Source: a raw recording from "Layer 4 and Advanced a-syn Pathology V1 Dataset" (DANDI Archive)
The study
The authors inject alpha-synuclein preformed fibrils, which seed Lewy-like aggregates, into mouse primary visual cortex (V1). They image neuronal calcium there in vivo, in layer 4 at 3-6 months after injection and, in another mouse line, at a later stage.

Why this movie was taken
It is one of many runs, spontaneous or with visual stimulation, collected to follow neuronal activity after injection. This is a spontaneous run, with no stimulus listed, in live Scnn1a-Cre:GCaMP8s mouse 1151, 5 months after injection; the file does not say whether it got fibrils or was a control. GCaMP8s, mainly in layer 4 excitatory neurons, brightens when they fire; it does not label aggregates. Left: two-photon fluorescence, fixed contrast. Right: same field, rise above each pixel's 30th percentile in this clip (dF/F), black 0% to white +98%; fine speckle is noise and embossed edges are tissue motion. The clip is 150 frames, 0.4 s apart (0-59.6 s), each averaging 4 raw frames (10 per second), cut from raw frames 2009-2608 of 3000. Averaging blurs fast events. Frames were rigidly aligned and smoothed; bleaching was not corrected. Spatial scale is not recorded; the view may be rotated or mirrored.

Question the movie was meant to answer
Without a listed stimulus, which cells in this V1 field change in calcium signal, how often, and are they active together or separately?

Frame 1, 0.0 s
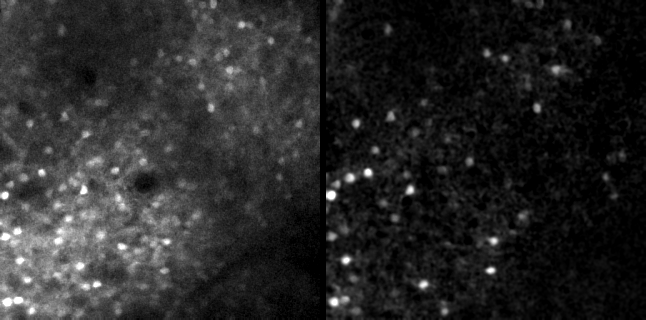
The excitatory neurons of mouse V1, mainly in layer 4, are at work here in a living brain. They normally receive visual input from the thalamus, excite one another locally and pass activity on to other layers. When one fires, calcium enters through voltage-gated channels and binds GCaMP8s, so its soma brightens, then fades as calcium is cleared. Without a listed stimulus, firing should reflect ongoing thalamic and cortical drive and the animal's arousal. The run asks which cells join in, how often, and whether together. Alpha-synuclein aggregates could alter this by disturbing synapses or excitability, but this animal's treatment is unknown and aggregates are unlabelled.

At this moment the network is sparsely active. A few dozen scattered somata stand above their own low baseline, including a row of neighbours at the edge of the densely labelled region, while most cells and the neuropil between them stay near baseline, arguing against a field-wide burst. Some somata are bright in raw fluorescence but show little rise, so their brightness probably reflects indicator level or sustained calcium rather than a fresh event. The round dark gaps are probably blood vessels. One frame shows coincidence within 0.4 s, not coordination; repeated co-activation would be needed.

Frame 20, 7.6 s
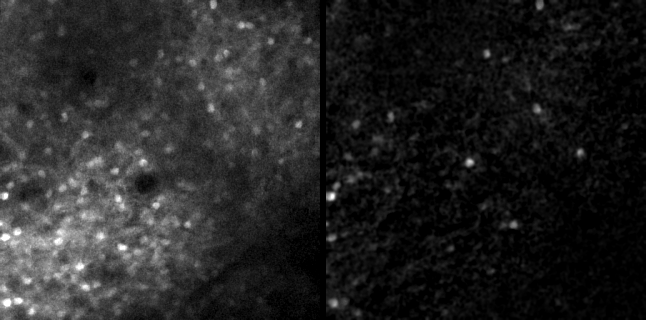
The network falls from a busier state into a quiet one. The somata active at the start mostly fade together between about 1 and 5 s, and by 6.4 s few stand clearly above baseline. This shared decline suggests a common drop in excitatory drive, perhaps with arousal, though one episode cannot establish that. GCaMP8s signals from single spikes usually fade in well under a second, so cells still bright at 2.4 s were probably firing repeatedly.

Within that decline, cells keep their own timing. One soma above the row peaks near 1.2 s, after others have begun to fade. In the row, two cells dim while a neighbour brightens at 5.2 s, and the outermost cell rises again by 7.6 s, so adjacency does not mean synchrony. At 7.6 s a few widely spaced neurons are up; at least two of these were also raised at 0 s, an early sign of repeated activity, with no field-wide burst.

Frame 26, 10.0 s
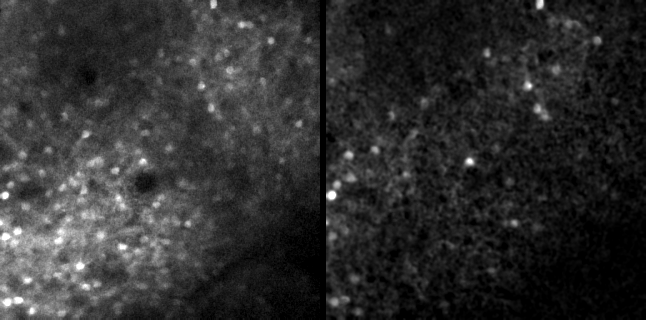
The network stays sparse but its membership turns over, with a modest recruitment of cells in the smaller labelled patch, away from the dense region. There, one neuron brightens from about 8.8 s, a second from about 9.2 s to a clear peak by 9.6-10.0 s, and a close neighbour of an already active cell joins at 10.0 s. These staggered starts suggest a gradual rise in shared local drive, or just independent firing that overlaps; they are not a synchronous burst.

Elsewhere, the neuron beside the round vessel and one at the edge of the dense region stay high throughout, so they are probably firing repeatedly rather than showing the tail of one event. Others are brief: one isolated cell active at 7.6 s fades within about 0.8 s, and another appears at 8.4 s and has mostly faded by 10.0 s. The faint haze at 10.0 s appears within 0.4 s while the outlines of cells and vessels hold their shape, so neuropil activity is a likelier source than a focus shift, though a slight shift is not excluded.

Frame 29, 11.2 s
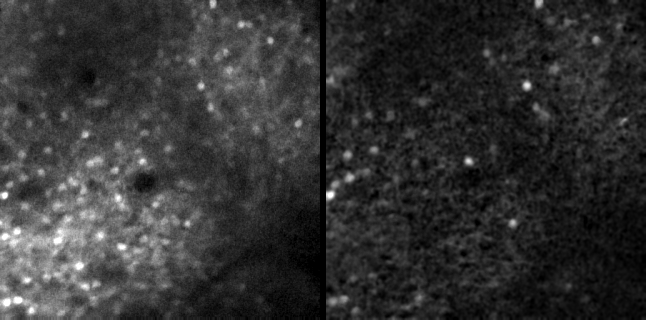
The recruitment in the smaller labelled patch breaks up, because its cells do not stop together. In the touching pair, one soma is brightest at about 10.4 s and falls steadily to a faint remnant by 11.2 s, while its dimmer partner fades less. The neuron just above them stays high throughout, so it is probably still firing as its neighbour's calcium clears. A shared drive could have brought them up, but each cell's own input and spiking seem to set how long it stays active.

Elsewhere, an isolated neuron rises at 10.4 s and is gone by 11.2 s, consistent with a single spike or short burst. A cell at the border of the dense region strengthens by 10.8 s and persists, while the neuron beside the round vessel eases down slightly. The diffuse signal does not come and go here: it stays about 12-16% above baseline and is highest at 11.2 s. Some frames look embossed, so tissue moves a little, but cell outlines hold, and sustained neuropil activity is the better reading. A soma at the outer side of the smaller patch shows a new rise at 11.2 s; its streaked shape is motion, but the rise itself could be firing.

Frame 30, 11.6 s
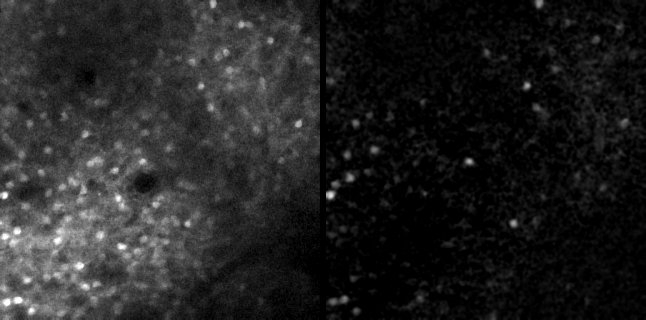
The same small set of neurons stays active while the diffuse signal around them collapses. The row at the edge of the dense region, the neuron beside the round vessel and the isolated border cell all remain clearly raised, though somewhat dimmer, which suggests continued firing. The drop, about 12-15% of baseline within 0.4 s, is nearly the same in both labelled areas and in cell-poor tissue, and the outlines of cells and vessels keep their match across it. A brief fall in neuropil activity therefore fits better than a focus shift: in layer 2/3 of mouse V1, neuropil calcium is coherent over at least 200 µm [PMC5519560], and its scattered or out-of-focus light would reach cell-poor tissue. A small axial shift cannot be excluded without an anatomical marker.

Two cells change against that background. A soma just above the row, barely raised at 11.2 s, brightens, probably through new spikes. The long-active neuron in the smaller patch falls noticeably, perhaps as its firing eases. These opposite changes again suggest individual timing rather than a shared burst.

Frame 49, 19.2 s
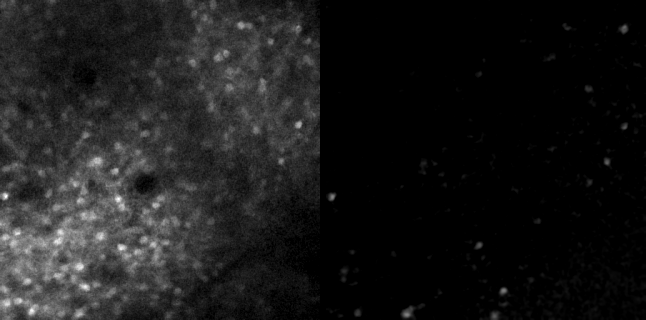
The set of neurons active earlier switches off, the field goes quiet, and a different, mostly scattered set takes over. The row at the edge of the dense region, the neuron beside the round vessel and the isolated border cell all dim from 12 s; most are near baseline by 14.0 s, though the outermost row cell takes until about 16 s and the border cell flickers weakly near 15 s. Like the first decline, this suggests a shared loss of drive.

Meanwhile a neuron at the outer side of the smaller patch rises by 13-14 s, peaks near 15.2 s and has lost over half its signal by 18.0 s, too long for one spike, so it probably fired a train. A few neighbours are weakly raised alongside it. At 18.4-19.2 s the outermost row cell is up again without its former partners, showing repeated activity that does not require the row to act together.

Diffuse signal is raised toward the smaller patch and the dense region's flank at 14.0-15.2 s and again at 18.0 s, but falls below baseline at about 17 s and 19 s, when the fewest somata are active. That parallel lull fits low drive to neuropil and somata alike, although some embossed frames show movement. Several cells at the field margin stay modestly raised, through firing or focus drift.

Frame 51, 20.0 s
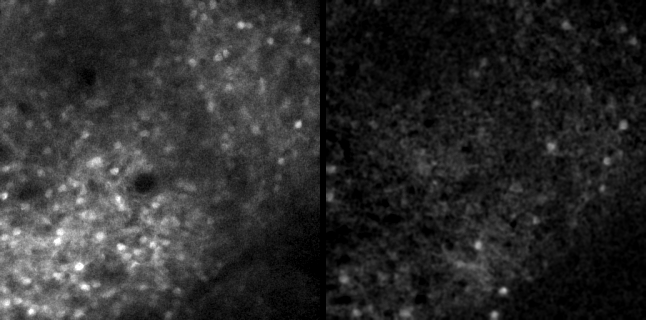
A broad neuropil-like signal rises through the tissue between the somata, just beginning at 19.6 s and widespread by 20.0 s, and several neurons begin to brighten with it. The rise is nearly the same proportion in the dense region, the smaller patch and the cell-poor tissue between, but small beyond the large vessel. Cell and vessel outlines keep their shape, so a wave of shared synaptic drive loading dendrites and axons explains it better than a shifted plane. The soma-sized dark spots fit this too: they mostly mark bright cell bodies that gain about as much light as their surroundings, which is a smaller fraction of their own baseline. An axial shift remains possible but is not needed.

One soma between the two labelled regions, barely raised at 19.6 s, stands out by 20.0 s, probably after new spikes, and a cell at the field margin beside the dense region starts to rise. More somata begin to climb here than at other neuropil rises of this kind so far, although most changes are weak. Several earlier cells hold steady, consistent with repeated firing, whereas the outermost row cell keeps fading, so any shared drive recruits only some of the neurons.

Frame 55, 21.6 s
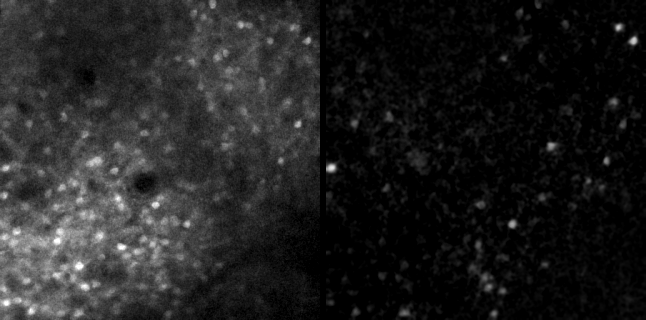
The diffuse signal peaks and dies away while a few scattered neurons become strongly active. The signal between somata is greatest at 20.4 s, declines through 21.2 s and is nearly gone by 21.6 s. A rise and fall of about a second and a half, similar across labelled and cell-poor tissue and without a lasting change in cell outlines, is probably neuropil responding to a wave of synaptic input. Thin processes brighten near its peak, as active dendrites or axons would, though slight movement could also bring them into view.

The neurons do not fade with it. A cell at the field margin beside the dense region brightens from 20.4 s, and two neighbours at the outer margin of the smaller patch rise by 20.8 s; all stay high to 21.6 s. At the border of the dense region, one soma appears at 20.8 s and peaks around 21.2 s, when another near the round vessel joins more weakly. Their starts cluster within about a second of the neuropil rise, which favours shared drive pushing a few excitable cells past threshold over purely independent firing. Meanwhile a soma within the dense region fades, and the one between the two labelled regions stays up, probably still firing.

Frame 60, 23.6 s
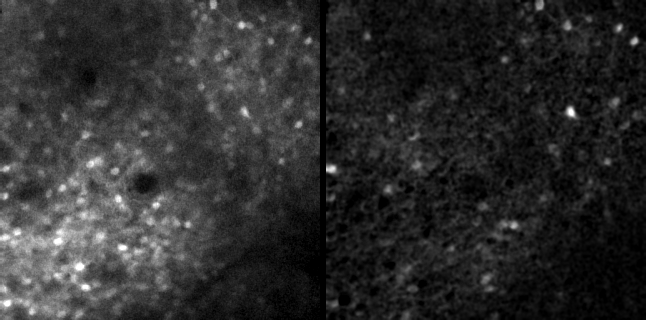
The network stays sparse, and individual neurons hand over activity without a group burst. In the smaller labelled patch, a neuron near baseline at 21.6 s begins to rise at 22.0 s, stands out by 22.4 s and is the strongest cell in the field by 23.6 s. A climb over more than a second outlasts a single GCaMP8s spike response, so this cell is probably firing a sustained or accelerating train. A soma near the dense region's upper edge also strengthens from 22.0 s and holds.

Other cells are winding down. The neuron near the round vessel peaks at 22.0 s and fades, while the one between the labelled regions, probably still firing at 21.6 s, is lost by 23.2 s. The border neuron holds to 22.8 s, then dims and smears sideways. The two outer-margin neighbours and the opposite margin cell stay raised.

Diffuse signal flickers at 22.0 s and returns by 23.6 s. Dark, soma-sized spots appear in it because bright, steady cell bodies rise proportionally less than their surroundings; with little distortion of the tissue, brief neuropil activity is the likelier source, though some embossing shows slight movement.

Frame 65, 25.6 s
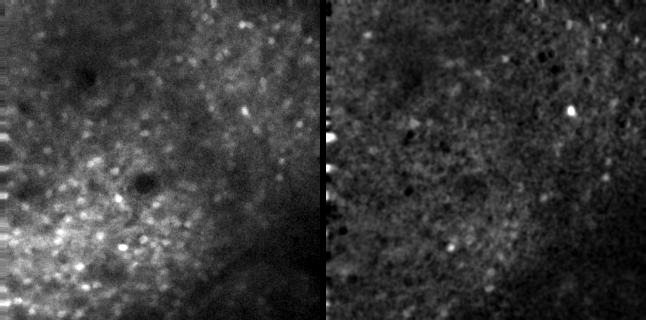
Activity stays with a few individual neurons, and the cells that change do so on separate schedules. The strongest neuron in the smaller patch remains high for the full 2 s, so its sustained firing probably continues. A second soma there is brightest around 24.0-24.4 s, then fades, while the two outer-margin neighbours have largely dimmed by 24.4 s. Within the dense region, one soma is up by 24.4 s and again at 25.6 s. Its blurred dip at 25.2 s could be movement rather than a pause in firing.

Diffuse signal and several weak somata rise along the dense region's flank at 24.0-24.8 s, then the haze spreads across most of the field by 25.6 s. Locally shared input is possible, and the rise began before the tissue distorted. From 24.8 s, however, parts of the field shift unevenly, about three times more than usual, so displacement now contaminates this signal. The field edge beside the dense region breaks into stretched stripes at 25.6 s, so margin signals in these frames are not reliable evidence of firing; the margin cell's earlier activity, seen while the edge was intact, still stands.

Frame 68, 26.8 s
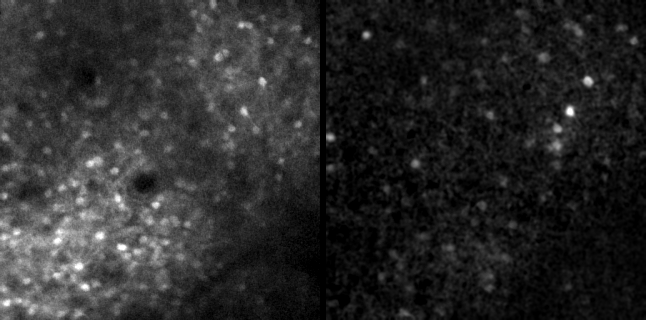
Neighbouring neurons in the smaller labelled patch are recruited one after another around the cell that has been strongest since 23.6 s. That cell stays high, so its sustained firing probably continues. Just below it, one soma rises at 26.0 s, is brightest at 26.4 s and is fading by 26.8 s, as another between them becomes distinct. A third, above, first shows at 26.4 s and is strong by 26.8 s. Such local, staggered onsets could reflect shared input or recurrent excitation, but one overlap cannot separate these from independent firing.

Elsewhere, an isolated neuron far from the patch, already weakly raised, brightens sharply at 26.0-26.4 s and then eases, while a soma at the dense region's upper edge emerges at 26.4 s and holds. The dense-region soma up at 25.6 s has largely faded by 26.0 s.

The haze collapses by 26.8 s as the stretched field edge recovers. Uneven displacement peaks at 26.0 s, so movement and neuropil activity cannot be separated in these frames. Somatic rises that persist through this collapse are the stronger evidence of firing.

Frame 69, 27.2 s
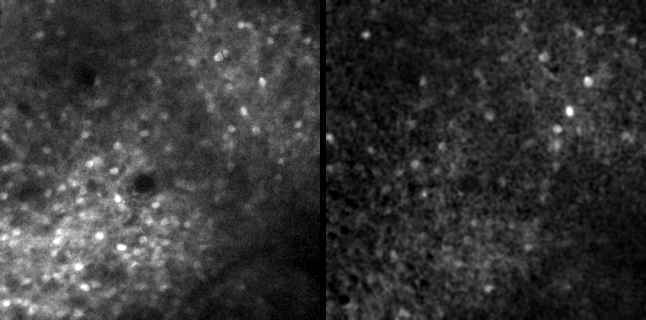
The active group in the smaller labelled patch stays on, with its membership still shifting. The long-active neuron and the one above it remain high, probably through continued firing. The soma between the long-active cell and the one below stays distinct, while that lower neighbour keeps fading. This extends the staggered sequence, but three cells overlapping for under a second still cannot separate shared input from independent spiking. The isolated neuron far from the patch and the soma at the dense region's upper edge both dim, as if their calcium were clearing.

Diffuse signal returns through both labelled regions within 0.4 s, now without the strong distortion seen around 26 s. Neuropil input therefore explains this rebound better than displacement. The soma-sized dark spots fit bright, steady cell bodies whose proportional rise is diluted by their own baseline. The fine process beside the long-active cell drops out of view, so a slight focus change may add to it, and the small, weak spots emerging near the dense region's upper edge are not yet convincing new activity.

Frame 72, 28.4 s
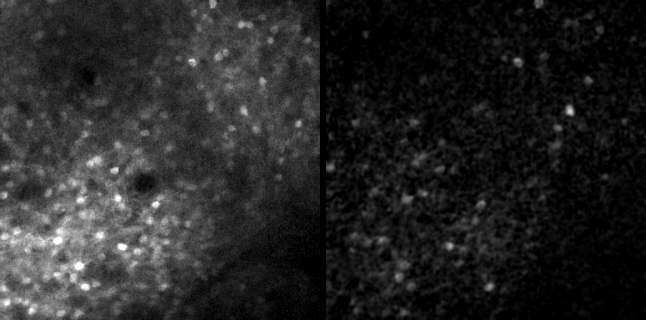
The group in the smaller labelled patch winds down, and activity passes to neurons elsewhere. The upper neuron fades stepwise from 27.6 s to a weak remnant at 28.4 s, a decline of about a second that looks like calcium clearing as its firing slows or stops. The soma below the long-active cell dims over the same period, and the lowest neighbour is mostly lost by 28.0 s. The long-active cell eases but remains the strongest, so it is probably still firing. Its partners overlapped with it only temporarily, which argues against one tightly locked group.

Meanwhile, a neuron at the patch's inner edge first shows at 28.0 s and is clear by 28.4 s, and another at the field margin rises alongside it. Several dense-region somata also become distinct by 28.4 s. The diffuse signal falls steadily over the same 1.2 s, in cell-poor tissue as well, which fits neuropil activity waning with the patch cells as well as it fits a focal change. The two new rises run against that fall, so they are probably fresh spiking; the weaker dense-region spots are less certain.

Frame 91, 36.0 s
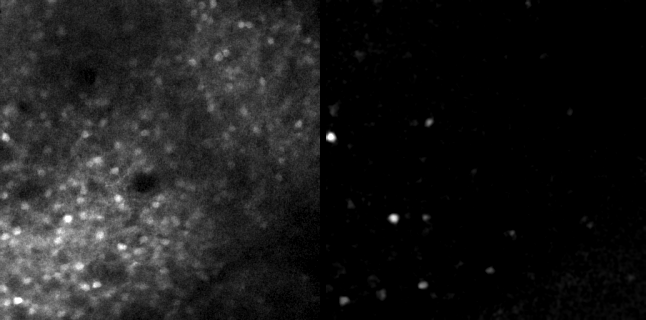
The network passes through a brief, busier episode and then a quiet trough before a different set of neurons takes over together. By 30.8 s two touching somata at the dense region's outer margin are active, with an isolated neuron near the upper vessel. From 31.2 s the margin cell beside the smaller patch becomes very bright, with short processes visible by 32.0 s, as expected from a strong burst that loads its dendrites with calcium. By 33.6 s the pair and the isolated neuron are near baseline and the margin cell is weaker. The neuropil signal falls with them while cell outlines hold, so a shared drop in drive is likely.

The long-active neuron stays high through 32.0 s, then fades to a trace by 36.0 s, ending a bout of about 12 s.

From that trough at least eight scattered neurons rise between 33.6 and 35.6 s. A dense-region soma climbs from faint to strong, probably through repeated firing; a distant margin cell, an isolated soma above the dense region and several weaker cells climb with it. They brighten while the background stays dark, so displacement is an unlikely cause. Their near-joint start hints at shared drive, without recruiting most of the field.

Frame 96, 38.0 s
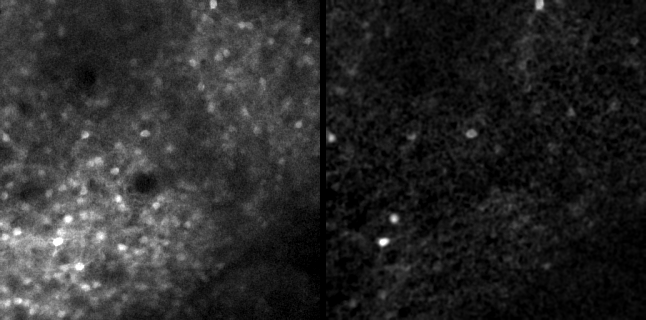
Activity passes to a newly recruited neuron in the dense region, just below the soma that was strong at 36.0 s, and calcium loads its processes as well as its soma. The new cell and its nearby process first brighten together at 36.8 s. By 37.2 s branching, dendrite-like processes stand out while its soma is only moderately raised. At 37.6 s the processes are still at full strength and the soma has become very bright; from 38.0 s the processes fade while the soma stays high. Because the diffuse signal is nearly absent at 37.2 s, these branches are probably a real signal from strong firing. The process nears its peak about one frame before the soma and fades earlier, as expected if thin dendrites, with more membrane per volume, load and clear calcium faster; at 0.4 s per frame the lead is only suggestive.

A margin cell at the smaller patch and a soma between the two labelled regions also climb from 36.8 s, so shared drive is possible. The earlier dense-region soma stays high, the distant margin cell eases from about 36.8 s, and several weaker somata fade. The diffuse signal returns by 38.0 s without tissue distortion, probably as neuropil activity.

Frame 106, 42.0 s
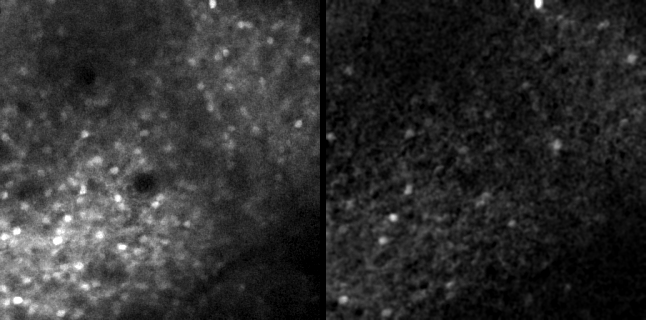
Firing persists in a few neurons while others join briefly, so sustained and transient activity coexist without a field-wide burst. The two neighbouring dense-region neurons stay raised for the full 4 s, far longer than a single-spike response, so both are probably firing repeatedly. The upper soma is the brighter of the two by 38.8-40.0 s, while the newer one drops from its 38.0-38.4 s peak and partly recovers by 40.8-41.2 s. They overlap but do not rise and fall together. The margin cell at the smaller patch strengthens by 38.8 s and stays very bright.

A third dense-region soma appears by 38.8 s, peaks near 40.0 s and is lost by 42.0 s, as the soma between the labelled regions fades. At the smaller patch's inner edge, one neuron climbs to about 41 s and then fades; another below the patch emerges at 41.2 s and holds. At 40.4 s the neuron beside the round vessel, active at 7-11 s, fires again for about a second, and branching processes light up above the dense region in the same frame.

The main active somata persist when the diffuse signal is lowest at 39.2 s, which supports real firing. Its later return, with cell outlines preserved, probably reflects neuropil activity rather than tissue shift.

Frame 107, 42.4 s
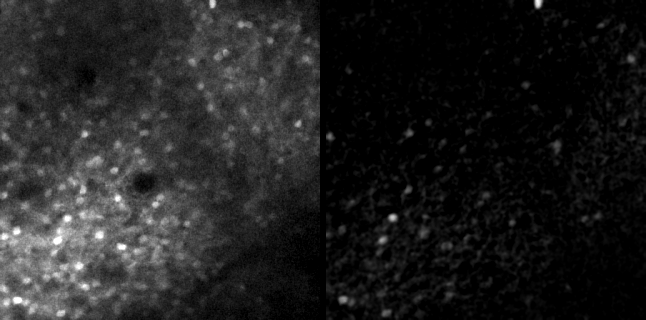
The firing pattern barely changes: the same few neurons stay active while the diffuse signal around them collapses within 0.4 s. The two neighbouring dense-region somata remain clearly raised, as does the margin cell at the smaller patch, so all three are probably still firing repeatedly. The diffuse signal falls by about 12-16% in the dense region, the smaller patch and cell-poor tissue alike, while cell and vessel outlines match before and after. A shared fall in neuropil activity explains that better than a focus shift, and a drop this fast is within what GCaMP8s can follow. Because the somata keep firing, the neuropil seems to follow a broad input that these few cells do not simply track.

Weaker changes remain hard to read. The soma at the dense region's upper border, the one between the labelled regions and one in the smaller patch all dim; calcium may be clearing, but some of the loss is surrounding neuropil light disappearing. Conversely, a few faint somata become distinct to either side of the active pair, against the falling background. They could be newly firing, or simply be easier to see as the background falls, so they need to persist before they count as recruitment.

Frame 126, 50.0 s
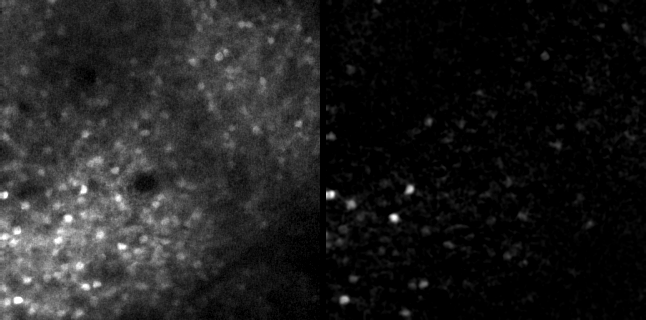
The network passes through a turnover and ends with several neurons of the dense region switching on together. The earlier firing winds down: the margin cell at the smaller patch has largely faded by 44.8 s, and the lower of the two dense-region neighbours dims to a trace. Its upper partner fades more slowly to a weak remnant near 48.0 s, then rebounds to strong by 50.0 s, probably through renewed spiking, so the two are not tightly coupled.

An isolated soma above the dense region and the distant margin cell jump up together at 43.6 s, as they did near 34 s, which hints at shared input. Both stay up to about 46 s and then wane. Two adjacent dense-region somata are bright at 47.2-47.6 s and mostly gone by 48.8 s.

Between 48.0 and 48.8 s, another margin neuron, a soma near the dense region's upper edge and several weaker dense-region cells start almost at once, as the rebound begins, with diffuse signal confined mainly to that side of the field. The strong cells persist after this haze fades, which supports real firing; so tight a start suggests locally shared drive. Most faint somata flanking the pair at 42.4 s were gone by 43.6 s, so they were not lasting recruitment.

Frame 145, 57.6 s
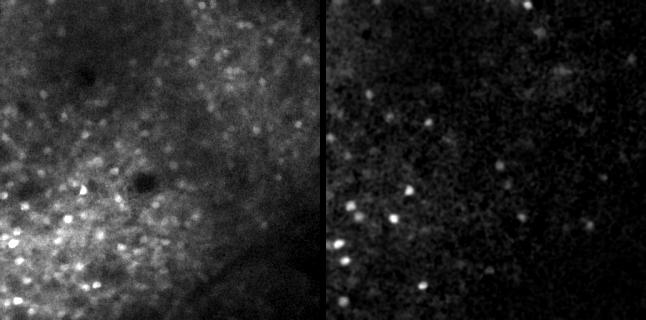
The dense region moves from a few sustained neurons toward broader recruitment. Its strongest soma stays high throughout, and the one nearer the upper edge remains clearly raised; both persist when the diffuse signal is lowest at 51.2-52.4 s, so both are probably still firing repeatedly. The margin neuron that was strong at 50.0 s fades by 52.4 s and is weak by 55.2 s.

New cells join gradually. The isolated soma above the dense region, which fired at 43.6-46 s, strengthens again by 52.4 s and holds, while one at the smaller patch's edge is bright by 53.6 s and stays up. Another isolated neuron peaks at 56.4 s, then dims.

Near the dense region's outer margin, two neighbours brighten by 55.2 s, dip at 56.4 s and are among the strongest cells by 57.6 s; a soma farther along follows the same course at lower contrast. This shared fluctuation hints at common drive, but a slight focus change could contribute, and the isolated neuron's opposite timing argues against a field-wide burst.

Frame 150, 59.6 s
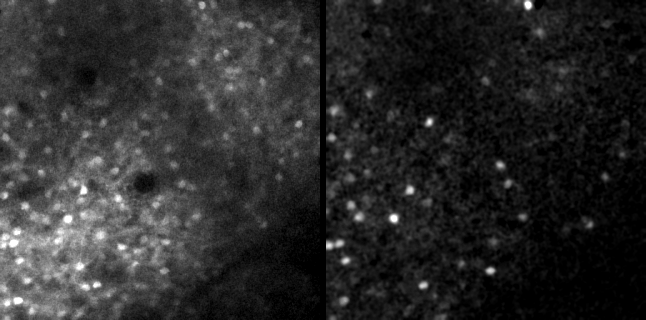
The broader recruitment of the dense region holds to the end of the clip, with cells still changing individually. Its strongest soma stays high throughout, so it is probably still firing repeatedly, while the two outer-margin neighbours hold to 59.2 s and then ease. Of two adjacent somata near them, one fades from 58.0 s as the other stays moderately raised.

At the dense region's far flank, a faint soma jumps within 0.4 s to near its peak at 58.4 s, holds at 58.8 s, then declines but is still raised at 59.6 s. That fast rise and slow fall fits a short burst followed by calcium clearance, perhaps with some continued spikes. A nearby cell rises weakly in the same frame, so shared input is possible. The isolated soma above the dense region dips and is bright again by 59.6 s.

Across this minute, sparse neurons fire in brief or sustained bouts. Some start together, near 20, 34-36 and 48.4 s, and a scattered group recurs, while a broad, neuropil-like signal waxes and wanes; none of these recruits most somata. This cannot be linked to alpha-synuclein without the treatment identity.

